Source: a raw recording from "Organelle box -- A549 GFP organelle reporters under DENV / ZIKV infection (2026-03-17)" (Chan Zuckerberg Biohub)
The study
Live A549 human lung adenocarcinoma cells, each well carrying one GFP-tagged marker (NPM1, H2BC21, ACTB, SLC3A2 or G3BP1), were imaged in 3D every 6 h on a spinning-disk confocal. There were two uninfected wells, one Dengue virus well and one Zika virus well.

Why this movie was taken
It is one field of uninfected control well B3, one of 35 fields with this marker (18 uninfected, 9 Dengue, 8 Zika), collected as a comparison set and not chosen for what it shows. Two grey panels show the same field. Left: GFP-tagged ACTB, a marker for the actin cytoskeleton, as a maximum projection that may not span the cells' whole depth; it is reduced in size and shown at gamma 0.7 with fixed contrast, so the brightest parts can saturate. Right: label-free phase, one plane, reconstructed from brightfield. Scale 0.353 µm per pixel. Only 3 frames, at 0, 6 and 12 h after the first frame; later frames had no cells in focus and were cut. Cells can move, divide or detach unseen between frames. No bleaching, drift or focus correction was added. No virus was added to this well, and no channel reports infection.

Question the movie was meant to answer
Without virus, what do cell shape, cell number and the GFP-ACTB signal look like at each time point, and do they change?

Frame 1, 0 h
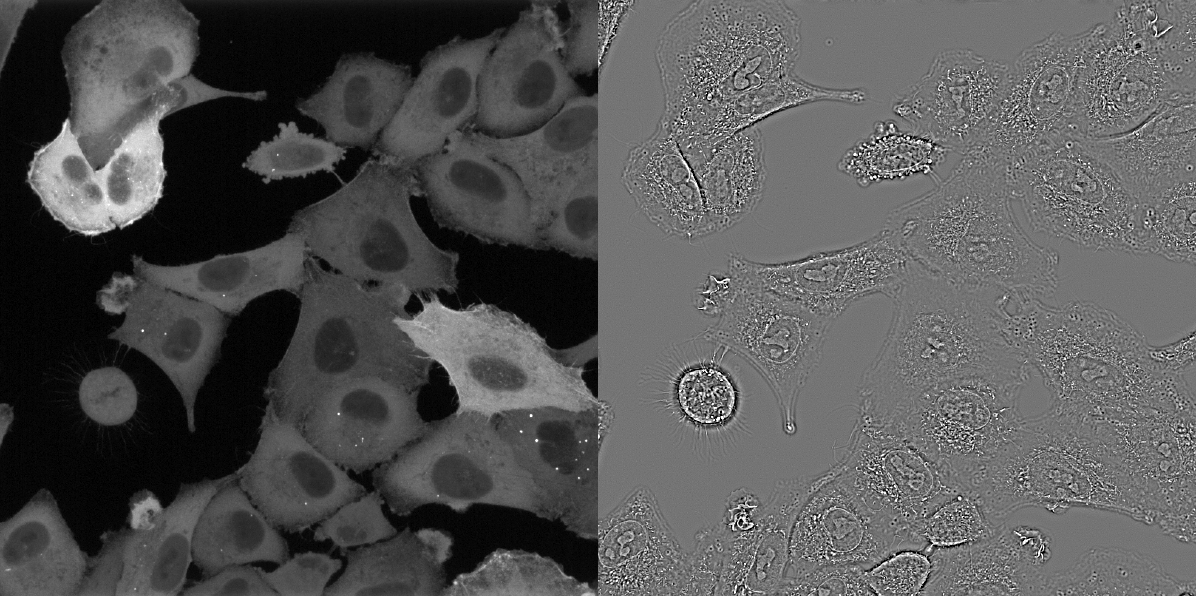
These A549 lung epithelial cells carry GFP-tagged β-actin, which cycles between soluble monomers and filaments that support the membrane, push out lamellipodia and filopodia, and contract with myosin. The uninfected well asks how much shape, cell number and actin signal vary over 12 h without virus, the baseline for judging Dengue and Zika wells.

At the start the culture is mostly spread, adherent and subconfluent: about 34 cells, counting those cut by the field's edge, form loose islands over roughly 60% of the substrate. GFP-ACTB fills the cytoplasm and is dimmer in nuclei, with few distinct stress fibres, so much of the visible signal is probably monomer or fine, unresolved network; edges, fine protrusions and a few crumpled marginal ruffles are richer in actin. A few cells are far brighter, including two tightly joined cells with irregular nuclei, probably reflecting uneven expression, though thickness also contributes.

Cells are caught at two stages of division. One has rounded up, retraction fibres still tether it to the substrate, and a dark bar across its middle fits a metaphase plate excluding actin. Two small, thick cells with faint nuclei are still linked by a thin bridge, as daughters are when only a phase-dense midbody joins them (PMC4891019). Another small cell, covered in blebs, has a contracting or weakly anchored cortex; it may be dying, respreading or migrating, and one frame cannot decide. Long tapering tails on other cells suggest migration.

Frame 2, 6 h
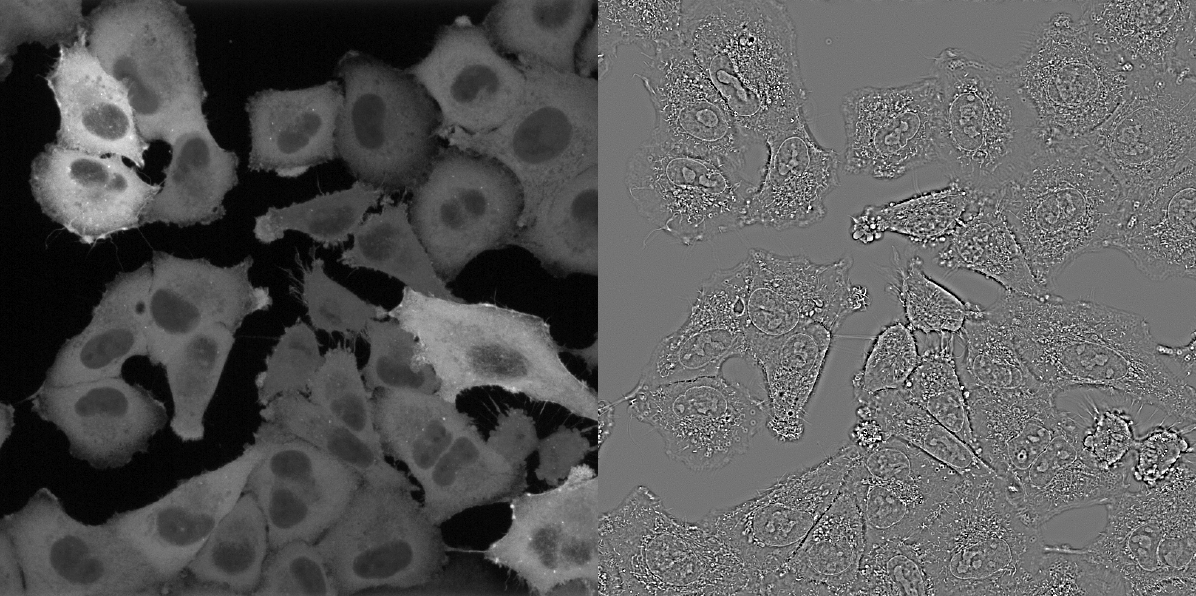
The uninfected cells have kept crawling and, it appears, dividing, so the sheet is rearranged and more crowded: about 39 cells now cover roughly 70% of the substrate. The metaphase cell is no longer rounded. Four spread cells now occupy an area that held it and two neighbours, as expected if it divided and both daughters respread, though the division itself fell between frames.

A compact, blebbed pair sits where one dim, spread cell had been. Its members are still joined by a narrow neck and tethered by retraction fibres, so they are almost certainly fresh daughters late in cytokinesis. Several broad, flat cells in the middle of the field have given way to a larger number of smaller, thicker, narrower cells with spiky, actin-rich edges. Some have small, faint nuclei and are probably recent daughters rebuilding adhesions, but contraction or neighbours moving in could look similar.

The two bright, joined cells have pulled partly apart, leaving a gap between them. What looks like a large and a small nucleus in one of them lies inside a single indented nuclear outline in phase, so it is more likely one lobed nucleus. GFP-ACTB remains diffuse and uneven between cells, with no field-wide change, consistent with stable expression differences. The blebbing cell cannot be traced confidently.

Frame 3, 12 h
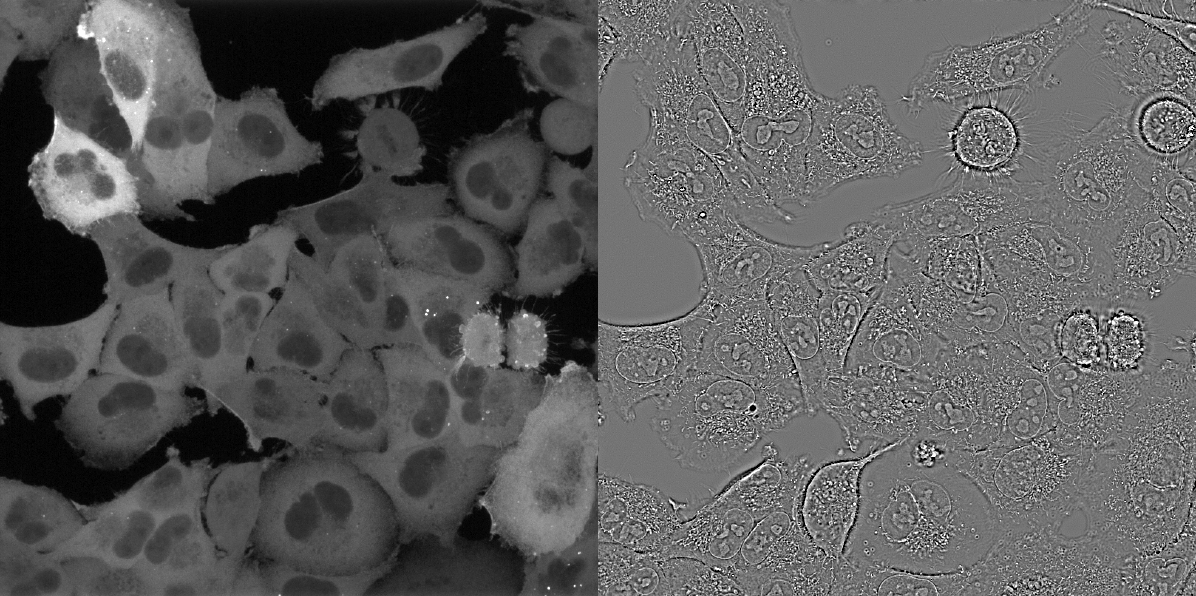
The uninfected cells are still dividing and are knitting into a more continuous sheet: about 45 cells now cover nearly 80% of the substrate. One rounded cell, anchored by radiating retraction fibres, has a dark central bar that fits a metaphase plate; a second, at the field's edge, is rounded and probably mitotic too. A bright, compact pair with facing flat sides looks like daughters in late cytokinesis or just after it. They lie where a bright spread cell sat at 6 h and are similarly bright, so that cell is their probable mother. Like the necked pair at 6 h, they are rough-edged and still tethered by retraction fibres.

Most of the narrow, spiky cells in the middle have given way to broad, flat, touching cells, with a few small, thick ones left among them, and the left and central islands have joined. Respreading, migration and added cells probably all contributed. Smooth, concave free edges with thin actin rims suggest tension between adhesions.

GFP-ACTB stays mostly diffuse and uneven between cells; typical signal inside cells is within about 10% of the 0 h level. Without virus, shape and crowding shift substantially while overall actin signal does not.

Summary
Adherent A549 cells use actin filaments to spread, crawl and hold their edges under tension, then remodel the cortex to round up and divide. At 0 h these uninfected cells formed loose, mostly spread islands with bare substrate between them. One mitotic cell was rounded, tethered by retraction fibres and crossed by a dark bar, probably a metaphase plate; two small cells still linked by a thin bridge were probably daughters finishing cytokinesis.

By 6 h the metaphase cell was no longer rounded, and four spread cells occupied the area that had held it and two neighbours, as expected if it had divided. A compact pair joined by a narrow neck sat where one spread cell had been. Broad cells in the middle of the field had given way to more numerous narrow, spiky ones, probably through division, contraction and migration together.

By 12 h most middle cells were broad and touching, and the left and central islands had joined. One rounded cell looked like metaphase, another was probably mitotic, and a bright, compact pair looked like fresh daughters. GFP-ACTB stayed mostly diffuse in the cytoplasm, dimmer in nuclei, with richer edges and a few much brighter cells.

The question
Mostly answered for this field. Shape varies without virus: spread and tailed cells at 0 h, narrow spiky cells at 6 h, a flatter, more continuous sheet at 12 h, with rounded cells at 0 and 12 h. Cell number appears to rise, from about 34 to 39 to 45 by eye, edge cells included, and cells cover about 62, 71 and 78% of the substrate. Dividing cells or pairs appear in every frame, but cells also cross the field's edges, so division and migration cannot be apportioned. Typical GFP-ACTB signal inside cells changes by only about 10%; total signal rises because more area is covered. Three other uninfected fields, one from this well, also fill in over the first 12 h with cell signal nearly steady. Rounding, blebs and spiky edges alone would therefore be weak evidence of infection. Six-hour gaps and no infected comparison limit the answer; it says nothing about viral effects.

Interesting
1. Several cells have lobed or apparently paired nuclei, including a bright cell at the upper left in every frame. In several, the apparent pair seen in projected GFP lies within one indented nuclear outline in phase, so these are probably lobed or folded nuclei. A few, including a very large, flat cell at 12 h, show two separate outlines and are probably binucleate, perhaps from failed cytokinesis. I am fairly sure of the shapes, less of the cause. DNA and membrane labels with imaging every few minutes would test it.

2. GFP-ACTB brightness differs strongly between neighbours, and both presumed daughters at 12 h are bright, like their probable mother. Expression level may be inherited; confidence is moderate to low because rounding also thickens cells. Lineage tracking with volume-corrected intensity would test it.

3. Some cells contain small bright puncta, clearest at 0 and 12 h. They could be actin on endosomes, tagged-protein aggregates or autofluorescent lysosomes. The puncta are clear, their identity is not. Phalloidin, endosome and lysosome markers, plus untagged cells, would separate these.

